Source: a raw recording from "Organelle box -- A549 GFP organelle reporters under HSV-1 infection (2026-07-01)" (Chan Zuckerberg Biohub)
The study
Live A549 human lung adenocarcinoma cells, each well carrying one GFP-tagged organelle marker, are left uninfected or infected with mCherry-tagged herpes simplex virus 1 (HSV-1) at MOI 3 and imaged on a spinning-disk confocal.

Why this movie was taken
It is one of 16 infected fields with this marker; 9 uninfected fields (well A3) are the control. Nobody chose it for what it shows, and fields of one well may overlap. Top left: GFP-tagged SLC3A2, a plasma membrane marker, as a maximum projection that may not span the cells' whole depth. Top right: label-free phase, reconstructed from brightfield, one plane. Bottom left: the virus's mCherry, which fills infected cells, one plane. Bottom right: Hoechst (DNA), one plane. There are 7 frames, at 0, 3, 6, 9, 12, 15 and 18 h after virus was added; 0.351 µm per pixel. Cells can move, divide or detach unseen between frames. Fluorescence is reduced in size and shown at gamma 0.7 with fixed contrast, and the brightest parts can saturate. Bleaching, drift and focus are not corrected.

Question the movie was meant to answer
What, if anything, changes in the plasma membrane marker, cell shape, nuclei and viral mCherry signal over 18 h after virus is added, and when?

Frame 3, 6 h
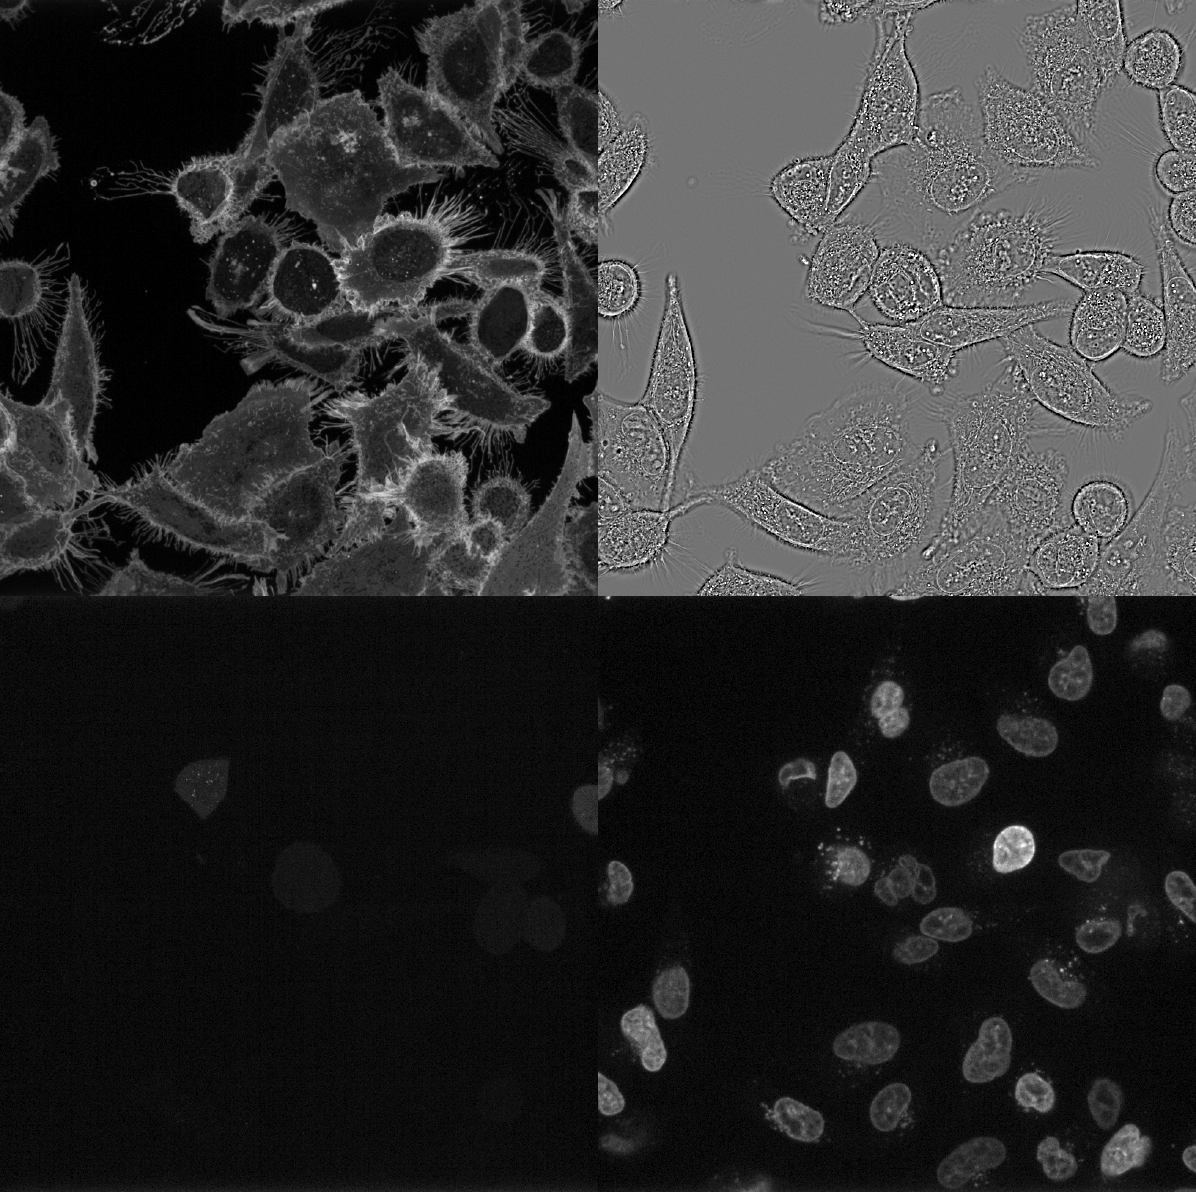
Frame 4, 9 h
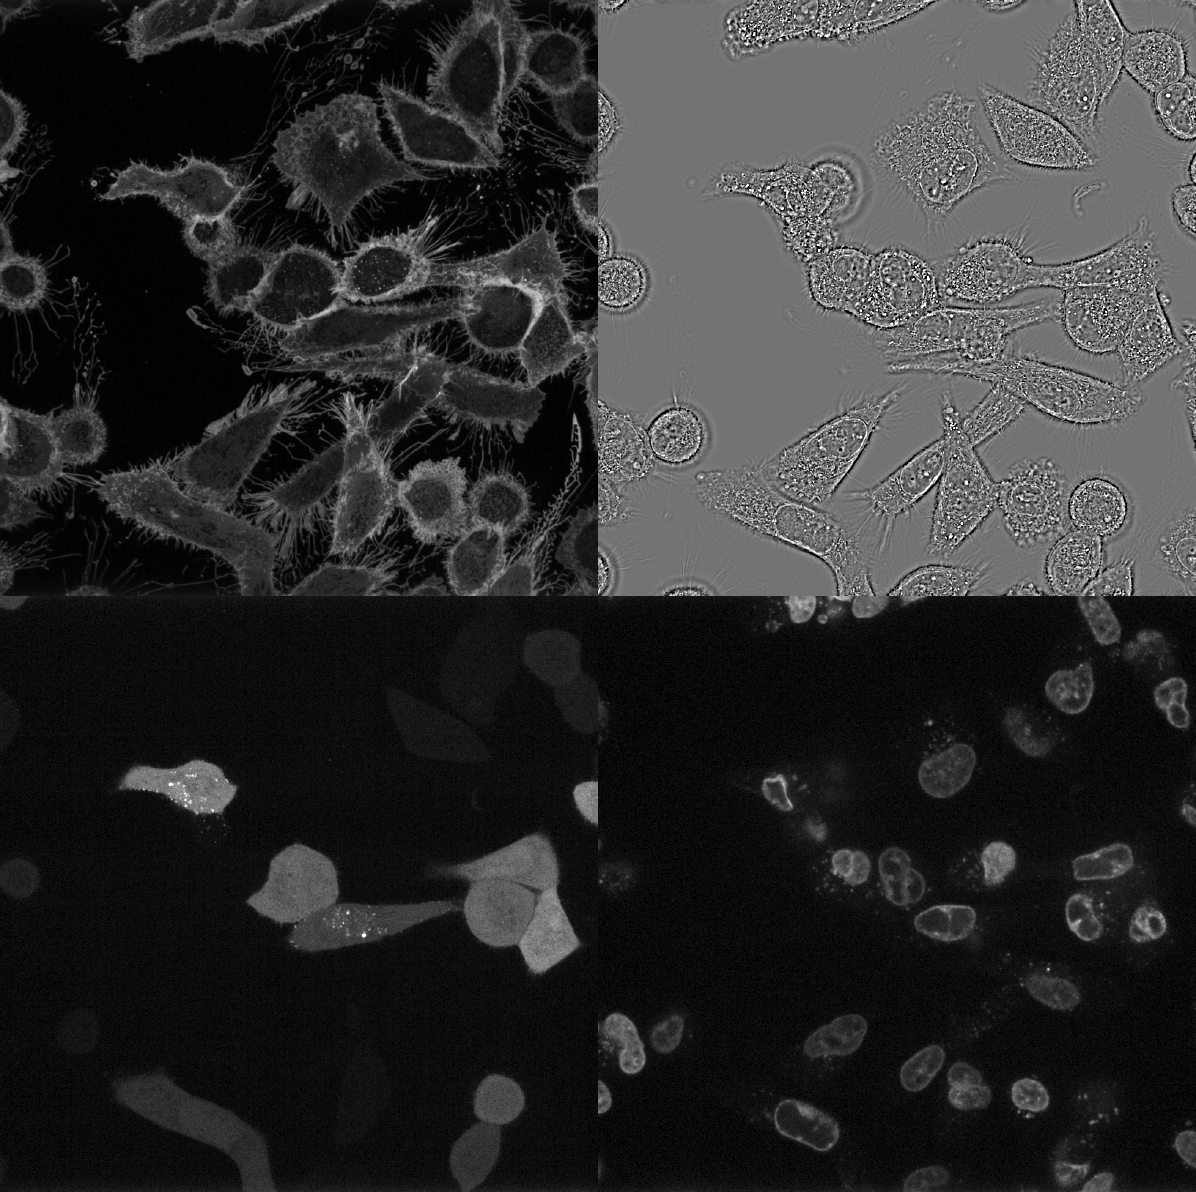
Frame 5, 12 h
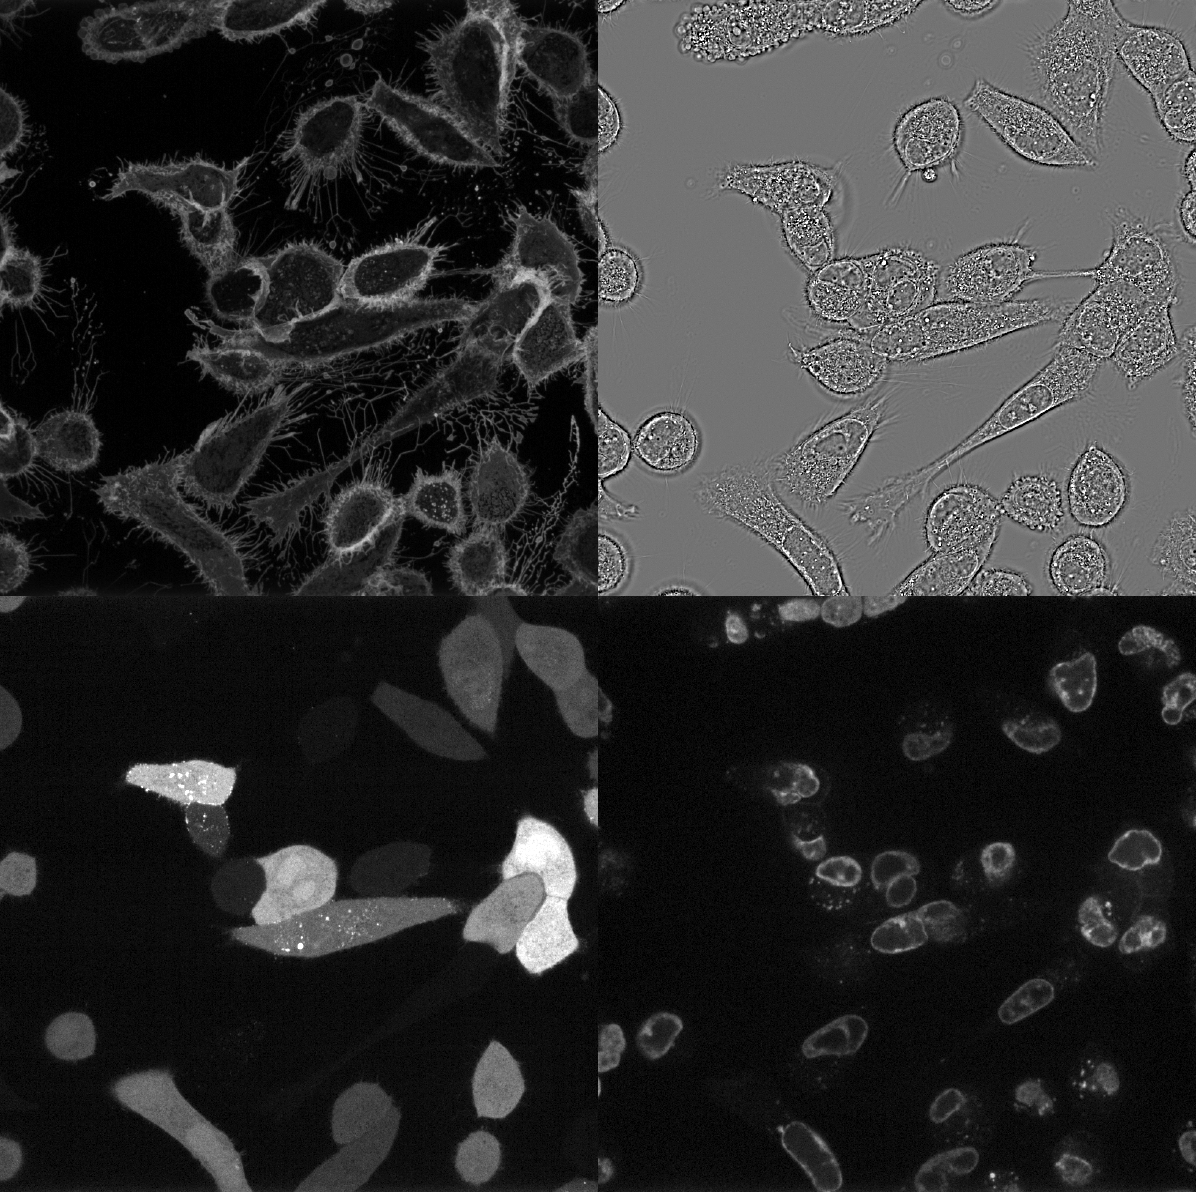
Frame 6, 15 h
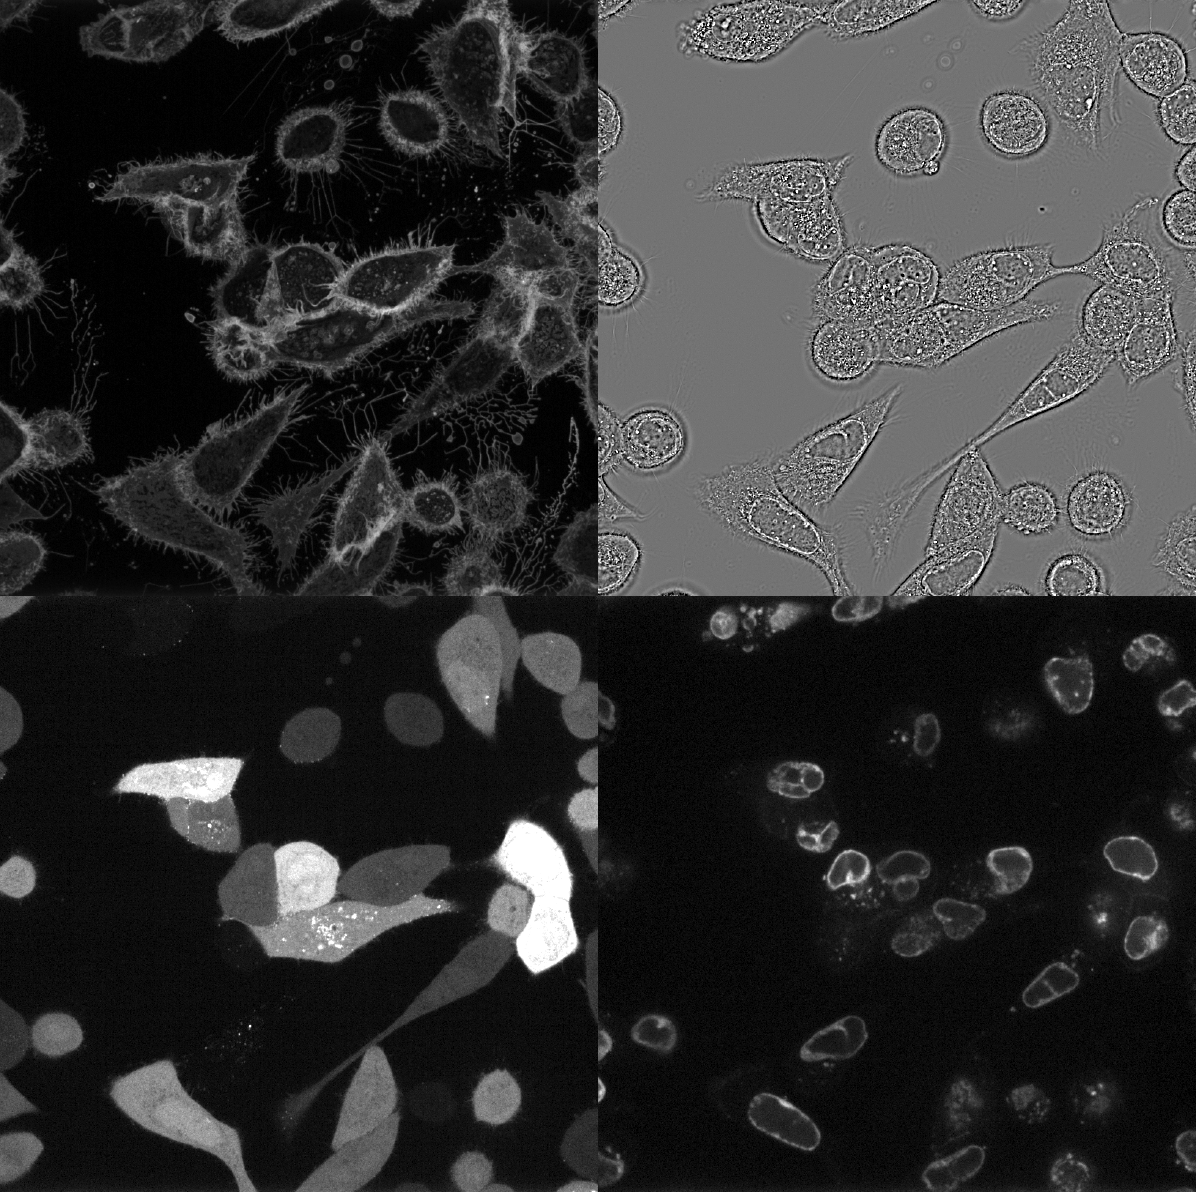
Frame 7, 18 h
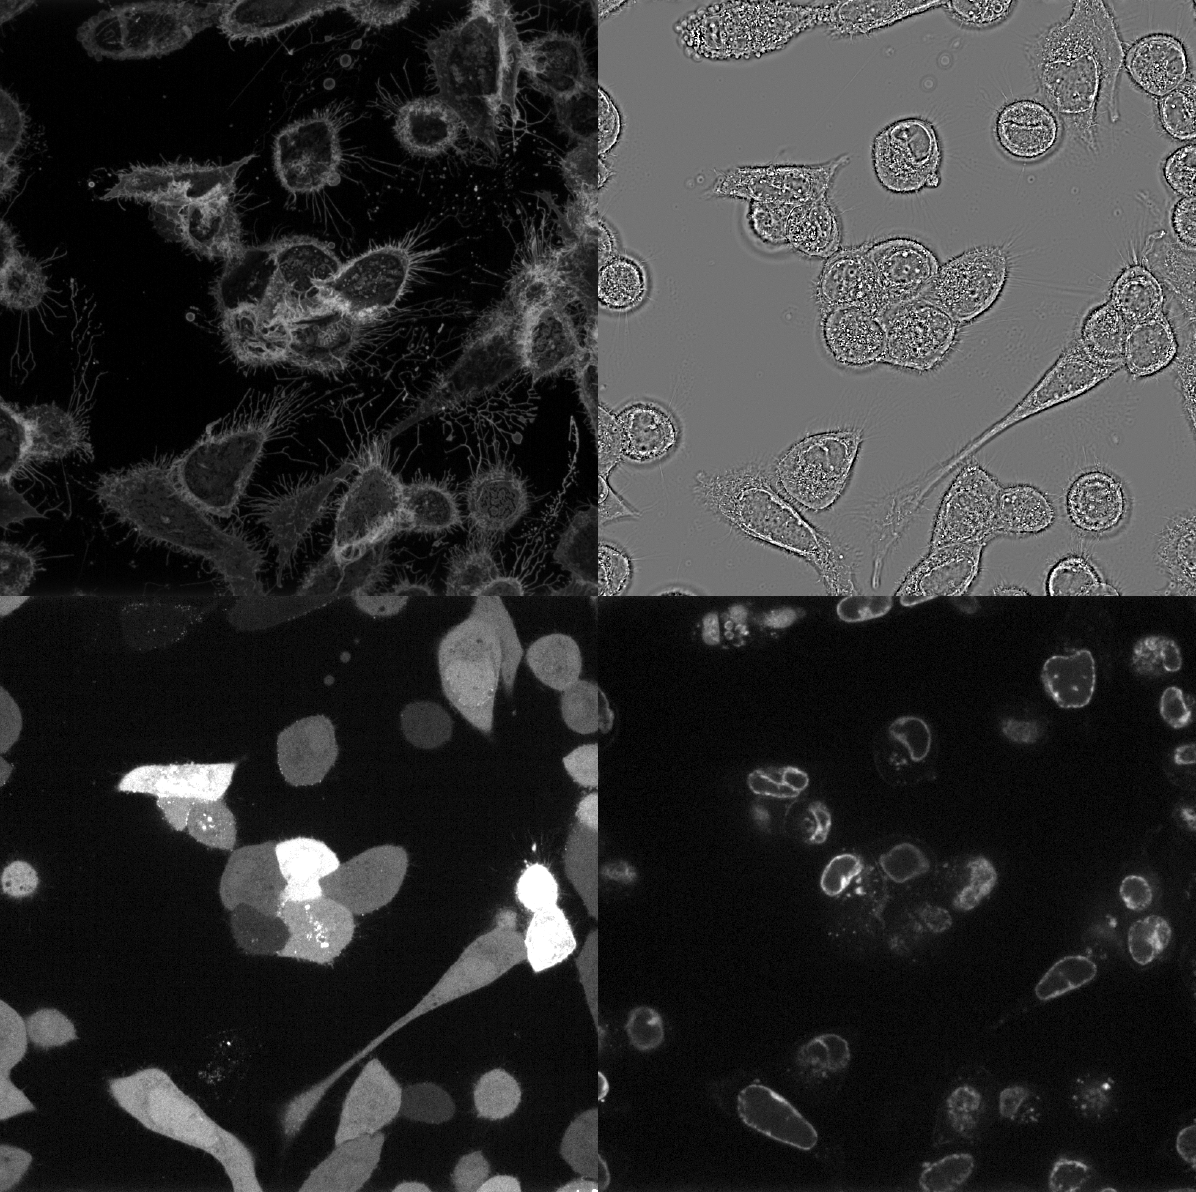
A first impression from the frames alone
Migrasome-like SLC3A2-lined swellings acquire mCherry and keep brightening. Round swellings outlined by SLC3A2 sit on residual fibres from 9 h. Small round mCherry bodies appear there faintly at 12 h and are clear at 15 h; two of three brighten again by 18 h. A sealed fragment should gain reporter only through maturation or local translation, so continued filling suggests a fibre connection to an infected cell. Connection and any role in carrying virus are inferred.

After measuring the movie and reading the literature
Some stranded membrane bubbles gain viral reporter
In herpes-infected cultures, four of nine followable membrane bubbles left on fibres behind retreating cells gained the viral red reporter over at least two successive 3-hour steps, but one later lost it all, and how it gets in is untested.

What could not be tested comes first. There is no bleaching, no translation block, no migrasome marker and one mCherry plane, so the route of filling is unknown. The uninfected fields are nearly confluent and expose almost no substrate, so they are no control.

What is seen: as infected A549 cells round up they leave SLC3A2-positive retraction fibres. In this field a cell had left a fan by 6 h, and by 9 h round swellings sat on it. Three grew to about 3 um. They are migrasome-like in position, size and outline; that identity is inferred. They hold no detectable DNA. None had mCherry above noise at 9 h. b1 and b2 were detectable at 12 h and b3 at 15 h; by 18 h b1 had reached 109 and b3 93, against a largest null value of 6. The first reader's observation is therefore confirmed.

It is not general. Of nine hand-picked bodies followed for three frames or more in three fields of one well, four rose over at least two consecutive steps, three rose once, and two stayed dark. Only b1 and b3 were still rising at 18 h. The one sustained repeat elsewhere, in B_3_15, climbed from 10 to 120 by 15 h and then lost everything at 18 h while its GFP was unchanged; leak, rupture or focus would each do this. A B_3_10 body was red only in a frame where the field shifted 4-5 px, so focus may account for it.

Could the display have made this? The GFP projection can join or hide fibres at different heights, so continuity or isolation in it proves little. The single mCherry plane can miss or cut through a body. b1 is the best case against that: constant ring size, same disc width at 12 and 18 h, clear in phase. Gamma was removed and nothing was saturated. Three-hour gaps hide detachment.

The interpretation is partly supported. Supply lasting hours fits better than chromophore maturation (b1 integral 1265, 4737, 9049). A fibre link fits b3 gaining volume with reporter and b2 draining while joined to top-edge cells. Against it, b1 and b3 looked isolated from 12 h on, and the linked b2 gained nothing more. The presumed parent is dimmer than b1, but a second attempt did not settle its identity.

The record has no paper. The nearest paper opened, PMC12510583, reviews virions in HSV-2 migrasomes. What remains new is reporter gain over hours in four single stranded bodies. Nothing here shows virus in them.

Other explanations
1. Local translation of trapped mRNA in a sealed body, about 22%. For: b1 and b3 look isolated; migrasomes contain mRNA (PMC8026638). Against: b3 gained volume as well; that paper shows translation in recipient cells only; untested here.
2. Focus: mCherry is one plane while GFP is a projection, about 15%. For: the B_3_10 body that appears at 15 h and is gone at 18 h does so in the one frame where all four bodies of that field shift 4-5 px; the B_3_15 loss at unchanged GFP could also be focus. Against for b1: no lateral shift, same disc width at 12 and 18 h, clear in phase.
3. Leak or rupture explaining the losses (not the gains): purified migrasomes were reported leaky to water-soluble dye and dextran tests (PMC8026638). Fits B_3_15 at 18 h, untested.
4. Chromophore maturation alone, about 5%: b1 rises 4-fold then 2.4-fold in successive 3-h steps, too slow (mCherry maturation is established knowledge).
5. Uptake from medium or debris, or fusion, about 8%: bodies exceed medium many-fold and some swellings on the same fan stay dark.
6. Concentration by shrinkage, about 5%: fits B_3_15 from 9 to 12 h (integral 2298 to 1278), not b1.

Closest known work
Nearest opened: PMC12510583 (passages read), review of virus-induced migrasomes; HSV-2 virions in migrasomes, purified ones infect HaCaT and CHO cells, vaccinia ones 1-3 um. Same: alphaherpesvirus, migrasomes, size. Differs: HSV-2, no reporter time course in single bodies in the passages read. The primary HSV-2 paper was not found or opened.
PMC12408842 (passages read), review: tethered then detached migrasomes, rigid membrane limits exchange, late leakiness. Differs: no filling after deposition in passages read.
PMC8026638 (passages read): about 30% of L929 migrasomes hold RNA, translated in recipient cells; leak test. Differs: no virus, no synthesis inside.
PMC11900186 (passages read): fibre bulges form by osmotic swelling or tension. Differs: no cargo filling over hours.
PMC9950420 (opened at a check, no match; abstract only): two-stage swelling. PMC5923088 (abstract only): HSV-1 microvesicles, not fibre-borne.
Left as new: the hour-scale gain of a viral reporter in single stranded bodies, in 4 of 9.

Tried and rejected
Automatic ring detection gave mostly fibre-mesh false positives, so bodies were picked by eye; the 4 of 9 is a hand-picked count, not a rate. First null set was inflated by cell edges; repeated with cell-free discs. Minimax connectivity reached background level and named no donor; its 'empty background' wrongly included cells. Parent tracking by nuclei stayed ambiguous. The 18 h B_3_15 reading was first set aside as spoiled by a nearby bright cell; a tighter background shows it is a true loss in that plane, so the repeat was narrowed. Infected-versus-uninfected counts rejected for lack of free substrate. Uneven illumination only in the top 12 px.

